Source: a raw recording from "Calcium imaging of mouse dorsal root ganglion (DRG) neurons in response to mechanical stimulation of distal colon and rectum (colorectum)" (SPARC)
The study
The authors keep DRGs (T12 to S1) connected to the colorectum ex vivo in warm Krebs solution, stimulate the colorectum by distension, mucosal shear and chemicals, and image sensory neurons to characterise colorectal afferents and map which ganglia hold them.

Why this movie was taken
It is one of many recordings, made by ganglion, focal layer and stimulus. This is the T13 ganglion of a 17.5-week female, zymosan group (not explained in the record). The file name indicates mucosal shear, fluid flow along the colorectal lining; onset times are not recorded. VGLUT2 neurons express GCaMP6f (brighter when calcium rises); few of a ganglion's neurons serve the colon. Top: widefield fluorescence, reduced in size. Bottom: same field, aligned, each spot's rise over its baseline relative to its surroundings (black none, white 4%), lightly smoothed. It hides field-wide changes; focus shifts, movement or debris can light it up, and rings or crescents are probably dust. 175 frames, 0 to 34.8 s, about 0.2 s apart, one kept in 12, so brief events can be missed. Scale unknown; the record's pixel size and frame rate do not fit this file.

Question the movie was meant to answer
Does calcium change in any neurons of this ganglion during the recording with mucosal shear, and if so where and when?

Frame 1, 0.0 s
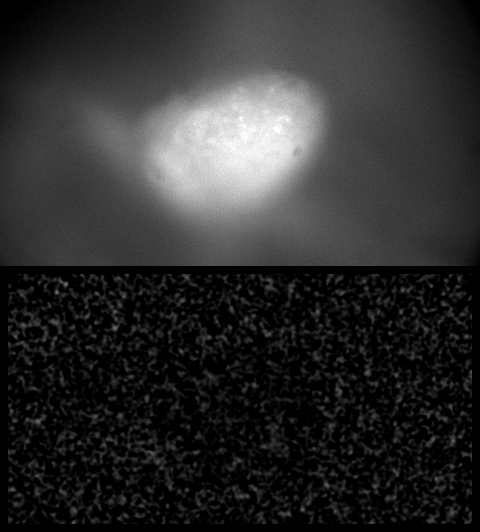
This T13 dorsal root ganglion holds the cell bodies of sensory neurons whose peripheral axons run to the body wall and viscera, a few of them to the colorectum, and whose central axons enter the spinal cord. When fluid shears the colorectal lining, mechanosensitive endings there can depolarise and send action potentials past the ganglion. Spikes that invade a soma open voltage-gated calcium channels, so GCaMP6f in these VGLUT2 neurons reports firing as a fast rise and a slower decay while calcium is buffered and pumped out. The recording therefore asks which somata, if any, take part. Zymosan, a yeast wall preparation, is used in other work to sensitise colorectal afferents, but its effect here cannot be judged from one animal.

At the start the ganglion appears quiet. Its oval body glows with resting GCaMP6f and scattered light, a fainter nerve or root leaves one end, and small bright somata are resolved only along one flank, so deeper neurons are probably blurred out. Those bright somata may simply hold more indicator or more resting calcium; brightness alone is not firing. The relative-change map shows only fine noise, with no soma-sized spot standing out in the ganglion. Whether shear has begun is unknown.

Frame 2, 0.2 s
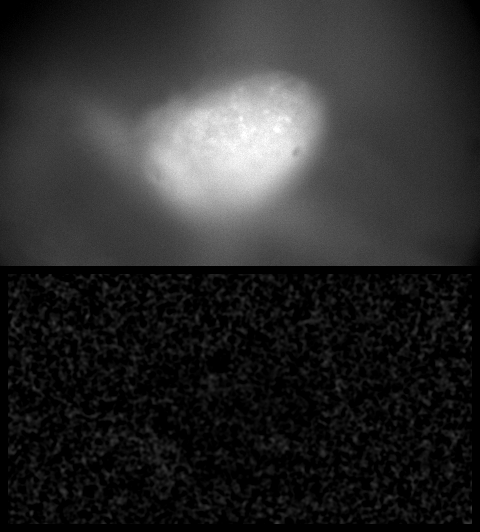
The ganglion stays quiet over these 0.2 s: no resolved soma shows a calcium rise. The bright cell bodies along the flank keep the same pattern and brightness, and the relative-change map holds mostly fine speckle, fainter than before and reshuffled between the two frames, as expected of camera noise rather than of cells. Two slightly denser patches near the lower ganglion edge are present in both frames, so they are not pure noise, but they are diffuse and have no cell's outline. Blurred calcium in neurons below the focal plane is one possible source; a slow settling of focus or glow is another.

In other neurons GCaMP6f rises within tens to a few hundred milliseconds of a spike burst and takes longer to decay, so a strongly firing, in-focus soma would probably have begun to brighten within this interval. Silence here is compatible with shear not yet having begun, with few colonic neurons in this focal layer, or with single spikes too weak to detect through the ganglion's blurred glow.

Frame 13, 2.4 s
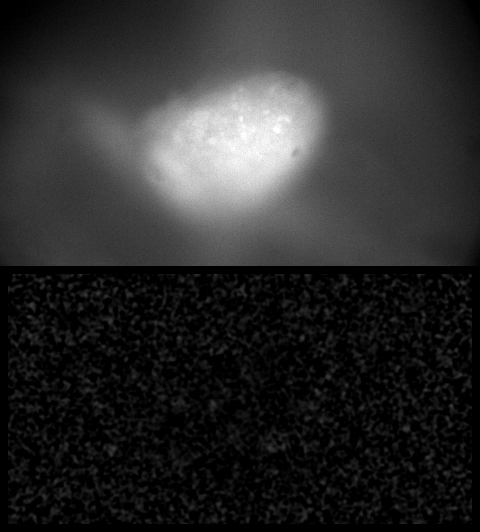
One neuron on the upper flank has probably fired a brief discharge, the first of the recording. Its site, at the outer rim of the resolved flank somata, lights at 1.6 s, is clearest at 1.8 to 2.0 s, weaker at 2.2 s and gone by 2.4 s. The spot is soma-sized and the raw fluorescence there rises about 3% against its surroundings. GCaMP6f can rise and fall this fast after one or a few spikes: in similar ganglia it resolved single action potentials (PMC6513768). The rise is still small beside what a sustained train should give. The other bright flank neurons keep their pattern, and the ganglion does not shift, so movement is an unlikely cause.

Two diffuse patches along the lower ganglion edge persist in roughly the same places. They are two to three times as wide as a resolved soma, as calcium in neurons below the focal plane would look after blurring, though a slow change of focus or glow could look similar. If shear is already under way, it has not yet strongly recruited the neurons in focus.

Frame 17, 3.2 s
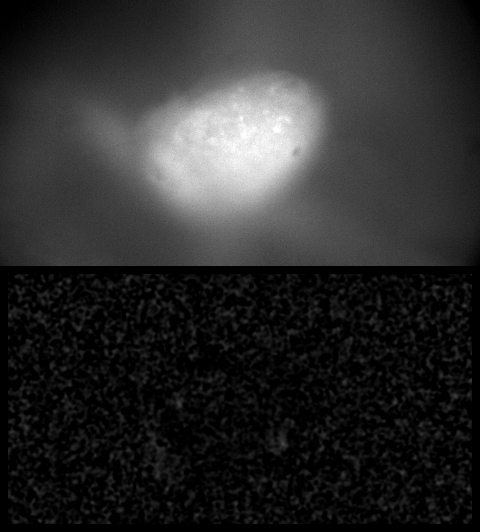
A second neuron may be starting to take up calcium: a soma-sized spot lies inside the ganglion toward the nerve end, just below the textured flank of resolved somata. It is barely above the noise at 2.4 s, compact by 2.8 to 3.0 s and a little fainter at 3.2 s. Staying in one place over several frames favours a cell over noise, and the time course could fit a few spikes, with calcium then being cleared. The raw fluorescence there rises only about 1%, too little to see by eye, so the soma is probably weakly active or lies below the focal plane.

The flank site that flashed at about 2 s shows a smaller, less certain flicker at 2.8 s. The lower-margin patches also strengthen over this interval, but the ganglion does not visibly shift, so a common tissue movement is not supported. A broad glow there could come from deeper neurons, or from a slow focus change. The bright flank neurons remain steady, so there is no sign of broad recruitment by shear.

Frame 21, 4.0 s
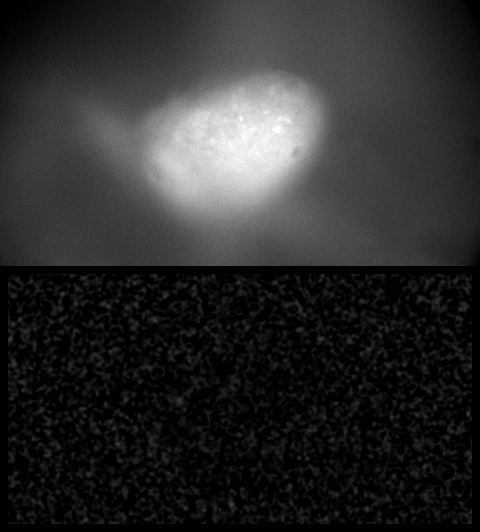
The candidate neuron toward the nerve end keeps a small calcium load over these 0.8 s and begins to lose it. Its spot stays in place, slightly dimmer at 3.4 s, stronger again through 3.6 and 3.8 s and weaker at 4.0 s, while the diffuse patches along the lower margin fade to near the noise by 3.8 to 4.0 s. The two signals therefore run separate courses, which argues against one movement or focus change behind both.

The neuron could be firing occasional spikes, each adding a little calcium before the last is cleared; the second small peak at 3.8 s fits that. The signal is weak, about 1% in the raw fluorescence, but it has stayed above the surrounding noise for more than a second at one soma-sized place. The fading patches could be blurred activity ending in deeper neurons, or a slow change of focus or glow. The bright flank neurons stay steady, giving no sign of a recruited group.

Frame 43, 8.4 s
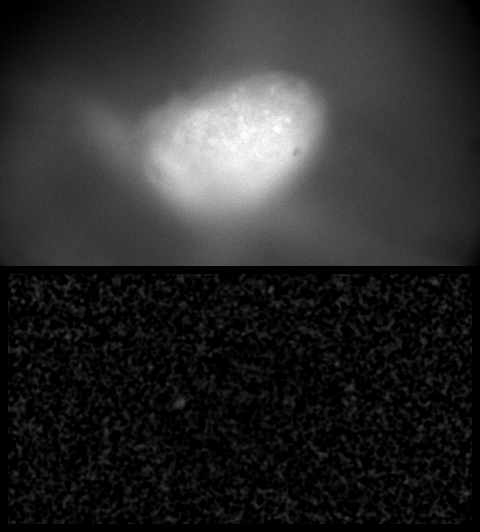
The neuron toward the nerve end is taking up calcium again. Its site stays close to the noise from 4.8 to 7.2 s, lights abruptly at 7.6 s, is strongest at 7.8 to 8.2 s and still holds a compact, soma-sized spot at 8.4 s, the clearest feature inside the ganglion. Recurrence at the same place, after more than three quiet seconds, favours one cell firing intermittently over random noise. In a deeper-focus recording of this same ganglion, made during a different stimulus, a round soma at this position gives a much stronger transient, so a neuron does lie here, probably below the present focal plane.

The rise is small, about 1.5% in the raw fluorescence, and too faint to see there by eye. A broader streak along the nerve-end margin at 6.2 s, gone by 7.0 s, follows the ganglion's edge and is not a cell; the candidate barely changes with it.

The bright flank neurons stay steady. Without a known onset, shear cannot be tied to this one weak signal, which could equally be spontaneous.

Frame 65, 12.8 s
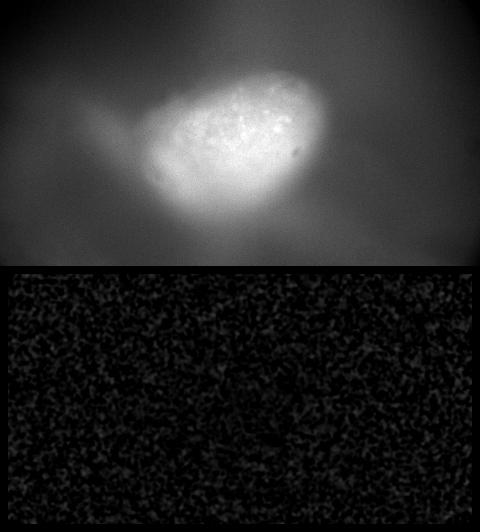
The neuron toward the nerve end clears one small calcium load and takes up another. Its spot stays compact through 9.0 s, is weaker from 9.2 to 10.2 s and lost in the noise at 10.4 to 10.6 s; it returns at the same place from about 11 s, is clear at 11.4 to 11.6 s and nearly gone by 12.0 s. Holding for over a second before fading suggests several spikes rather than one, with buffering and pumping removing the calcium between discharges.

The upper-flank neuron also discharges briefly. Its spot rises at 10.4 s, peaks at 10.6 s and is gone by 11.2 s, at the same place as the flash near 2 s and with a similar rise of about 3% in the raw fluorescence. That makes one cell firing sparsely more likely than chance noise. A weaker glow builds there again from 12.4 s and is still present at 12.8 s, so this neuron is not fully quiet at the end.

The two cells peak at different times, and no wider group is recruited. Such sparse, unsynchronised discharges could be spontaneous.

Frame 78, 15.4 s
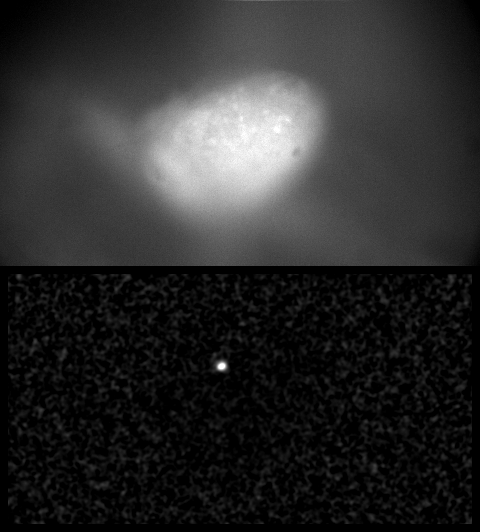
One neuron in the ganglion is now certainly loading calcium, the first strong transient of the recording. Its soma lies at the outer rim of the upper flank, at the place of the brief flashes near 2.0 and 10.6 s, so those were probably weaker discharges of the same cell. A low rise already under way at 12.8 s peaks at 13.4 s, at about 3% in the raw fluorescence, and is over by 14.0 s. The large transient starts at 14.6 s, is plain at 14.8 to 15.0 s, passes the map's 4% ceiling by 15.2 s and is still climbing at 15.4 s. A rise lasting 0.8 s or more suggests a train of spikes, each opening calcium channels before the last load is cleared.

By 15.4 s the raw fluorescence there stands about 9% above its earlier level relative to its surroundings, and the true change in the cell is probably larger, because blurred light dilutes it. The signal is round and soma-sized, the ganglion does not move, and neighbouring neurons stay quiet, which argues against movement or focus drift.

A lone strong responder would fit a sparse colonic supply, but without an onset time, shear-evoked and spontaneous firing cannot be separated.

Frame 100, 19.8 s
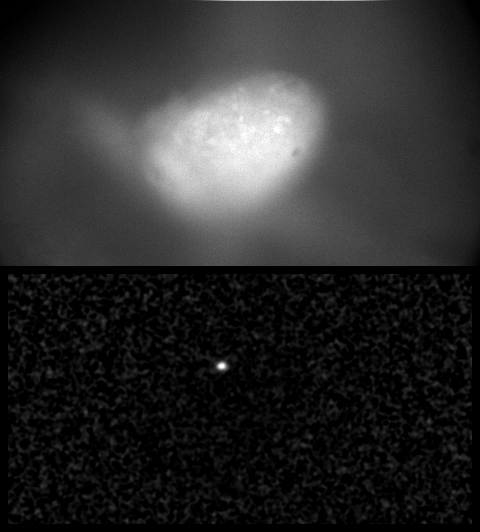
The firing neuron on the upper flank holds a high calcium load for several seconds and then begins to clear it. The map is at its ceiling through 19.0 s, but the raw fluorescence shows the course beneath it: a climb to about 12% over its surroundings by 16.0 to 17.2 s, a slow sag to 10 to 11% by 19.0 s, and a faster fall to about 7% by 19.8 s. The soma now stands out in the raw fluorescence as a round cell that was not resolved before it fired. Calcium probably kept entering during continued spiking, since no separate bursts show in the plateau, with buffering and pumping gaining as firing slows. DRG somata can need seconds to clear a load (about 2.6 s for 63% decay in one GCaMP6s study, PMC6709205), so slow clearance contributes too.

The transient stays confined to this soma. The neuron toward the nerve end gives another small, brief rise at its own site, from 18.8 to 19.4 s, its strongest so far, and is near the noise by 19.8 s. A sustained discharge would suit a slowly adapting ending under continuing shear, but ongoing spontaneous firing could look the same.

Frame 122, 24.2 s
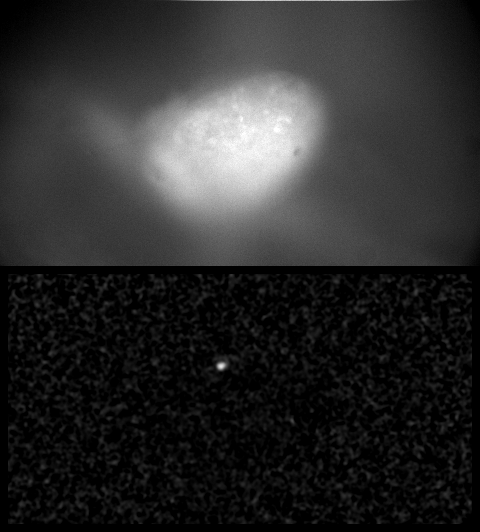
The firing neuron on the upper flank is unloading calcium slowly and unevenly, so it has probably not fallen silent. Its signal dips at about 20.4 s, recovers by 21.0 s and holds until 22.6 s, falls to its weakest since onset at 23.4 to 23.6 s, then partly rebounds by 24.2 s. Pumping and buffering alone should give a smooth decline, so the rebounds suggest further spikes or short bursts still letting calcium in. This weakens my alternative of slow clearance after one large load. The rebounds are only 1 to 2% of the raw fluorescence, but the other bright somata keep steady contrast and the ganglion does not shift, so focus changes are an unlikely source.

The neuron is still well above baseline about nine seconds after onset, while its neighbours show nothing above noise and the neuron toward the nerve end has returned close to it. Waning but persistent discharge would suit an ending adapting to continued shear, or spontaneous firing winding down; neither can be chosen without the stimulus times.

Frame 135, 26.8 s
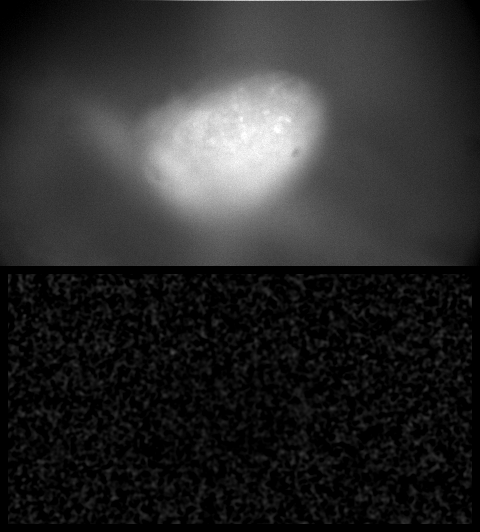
The firing neuron on the upper flank has probably almost stopped spiking and cleared most of its calcium load, ending a transient of about 12 s. Its signal falls from 24.2 to 25.2 s, shows a last small rise at 25.4 s, then declines through 25.8 and 26.0 s to the noise by 26.4 to 26.8 s. A few last spikes may have sustained that brief hold; once they ceased, buffering and pumping could bring calcium down unopposed.

This final drop takes just under a second, so the cell can clear a moderate load quickly, which further weakens slow clearance of one large load as the cause of the long plateau. The raw fluorescence follows the same course while the ganglion stays in place and other somata keep their contrast, so focus drift did not create the ending. It still lies about 1% above its earliest level, so a little residual calcium or sparse firing may remain.

No other neuron takes over. The near-stop could mean the ending adapted, shear ended, or a spontaneous discharge ran out; continued silence would confirm the return to baseline.

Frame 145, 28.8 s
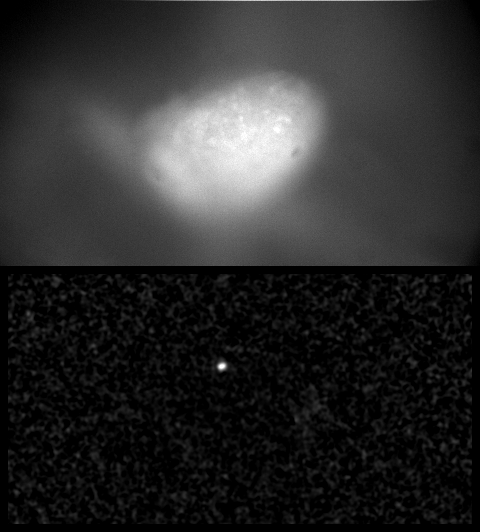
The upper-flank neuron that fired before is loading calcium again, at exactly the same soma-sized site. It is silent only around 26.4 to 26.8 s; a weak glow is back by 27.0 to 27.6 s, brighter at 27.8 s, clear at 28.2 and 28.4 s, and past the map's ceiling by 28.6 to 28.8 s. A slow start followed by a climb lasting about a second suggests scattered spikes and then a faster train, adding calcium quicker than the cell removes it. Its ending or axon therefore remains excitable after a pause of only about half a second at the noise level.

The raw fluorescence at the site rises with the map, to about 7% over its surroundings, while the ganglion stays in place and neighbouring bright somata keep their contrast. A focus excursion is thus unlikely to explain either the pause or the return.

The diffuse patch near the far margin at 28.8 s is too broad for one soma and lies beside a dark speck there, so it probably reflects slight movement of that speck. No second neuron clearly joins. A renewed burst could follow changing shear or arise spontaneously.

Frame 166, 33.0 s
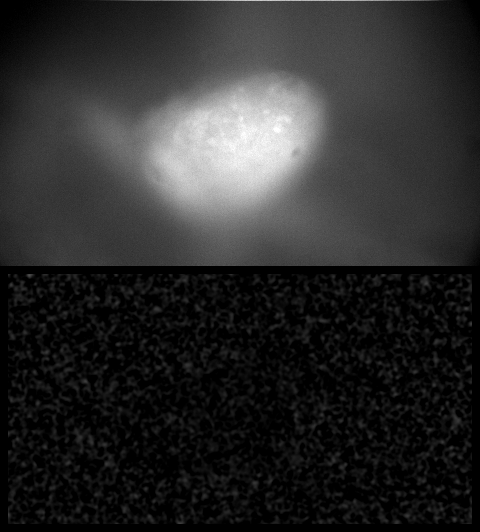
The firing neuron on the upper flank has wound down its second discharge and returned close to baseline. Its calcium signal peaks at about 29.2 s, sags until 30.6 s, rebounds back to the map's ceiling at 31.0 s, then falls stepwise, weaker by 31.8 s, faint at 32.6 s and lost in the noise by 33.0 s. The rebound points to a further short burst, since clearance alone would not reverse. The final fall takes about two seconds, so dwindling spikes may have kept admitting calcium while pumps and buffers removed it, or the cell may simply need that long to clear its load.

The fade stays at one fixed, soma-sized spot, without a shift of the ganglion, and the raw fluorescence follows it, which fits calcium clearance rather than focus drift. It supports a real second transient. At about 5 s, and about 8% at its raw peak, it is shorter and smaller than the first, which could reflect adaptation of the ending, briefer shear or irregular spontaneous firing. No other neuron joins, so clear activity remains confined to this site.

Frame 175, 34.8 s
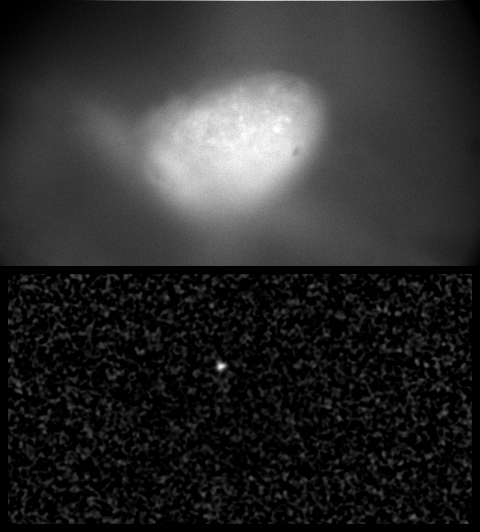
The upper-flank neuron that fired twice before is loading calcium again, its third large episode. Its site is silent at 33.0 to 33.4 s, lit at 33.6 s, distinct and level at 33.8 to 34.2 s, then climbs to near the map's ceiling by 34.8 s. A rise in two steps lasting over a second again suggests repeated spikes admitting calcium faster than pumps and buffers remove it, after less than a second near baseline.

Speckle rises across the map in the last frame, much as it did in the first, so it belongs to the ends of the processed record, not to the tissue. The raw fluorescence confirms the climb, reaching about 6.5% over its surroundings, while the other somata keep their contrast. No neighbour joins.

Calcium therefore changes strongly at one site, in episodes from about 14.6, 27 and 33.6 s, the last cut off by the recording's end, after weaker discharges earlier. Such bursting could follow pulsed shear or gut movement, or be intrinsic. The same neuron is also irregularly active in another recording of this ganglion made during probable distension, so it cannot be called a shear-specific colonic afferent.

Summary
DRG somata report activity in their axons: spikes reaching a soma open calcium channels, GCaMP6f brightens, and buffering and pumps then restore baseline. In this T13 ganglion two neurons do so. One, at the outer rim of the upper flank, fired weakly near 2.0, 10.6 and 12.4–13.8 s (about 3% in the raw fluorescence). It then rose strongly from 14.6 s, passed the map's 4% ceiling by 15.2 s, peaked near 12% at 16–17 s, and declined unevenly to noise by 26.4 s. The same site rose again from about 27 s, faded by 33.0 s, and rose a third time from 33.6 s to the end. A second, much weaker neuron toward the nerve end rose at about 2.4–4, 7.6–10, 11–11.8 and 18.8–19.4 s. The long episodes probably reflect spike trains with calcium still entering during the decline. No other neuron clearly joined, and the ganglion did not move. Whether shear, gut movement or intrinsic excitability drove these cells is unknown.

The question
Partly answered. Calcium changes clearly in one neuron, on the upper flank, in three large episodes: 14.6–26.4 s (15.4 and 19.0 s high, 26.8 s gone), about 27–33 s (28.8 s high, 33.0 s gone), and from 33.6 s to the end, preceded by small discharges at the same place. It very probably changes, weakly, in a second neuron toward the nerve end (3.0, 8.0, 11.4 and 19.0 s); a soma at that position gives a strong transient in a deeper-focus recording of this ganglion. The movie cannot show that shear caused either, because stimulus times are missing, and blurred, deep or brief responders could be missed. The flank neuron is also irregularly active, more weakly, in the probable distension recording at this layer, so its activity is not specific to shear. Nor does the movie identify either cell as colonic.

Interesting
1. The flank neuron fires in repeated episodes, from brief flashes to a 12 s discharge, with pauses under a second between the large ones. This could mean pulsed drive, ongoing spontaneous firing or a muscular-mucosal afferent, a class that answers both flow and distension in lumbosacral ganglia (PMC6513768). I am sure of the repetition, not of its cause. Spontaneous transients occur in DRG in inflammatory pain and stop when the nerve is blocked with lidocaine (PMC11017743). Synchronised flow and pressure records, a no-flow control and nerve block would separate these.

2. The neuron toward the nerve end shows the limit of one focal plane: about 1–2% here, several times more in the deeper-focus recording. The broad patches at the lower margin in the first four seconds may likewise be deeper cells, though a slow change of focus or glow is possible. Volumetric imaging would test this.

3. The first decline rebounds at 21.0–22.6 and 24.2 s and the second at 31.0 s, suggesting continued spikes with partial adaptation. Confidence is moderate, because sampling is sparse, although raw fluorescence shows the same rebounds and other somata stay steady. The full-rate trace, with single-unit recording, would test it.

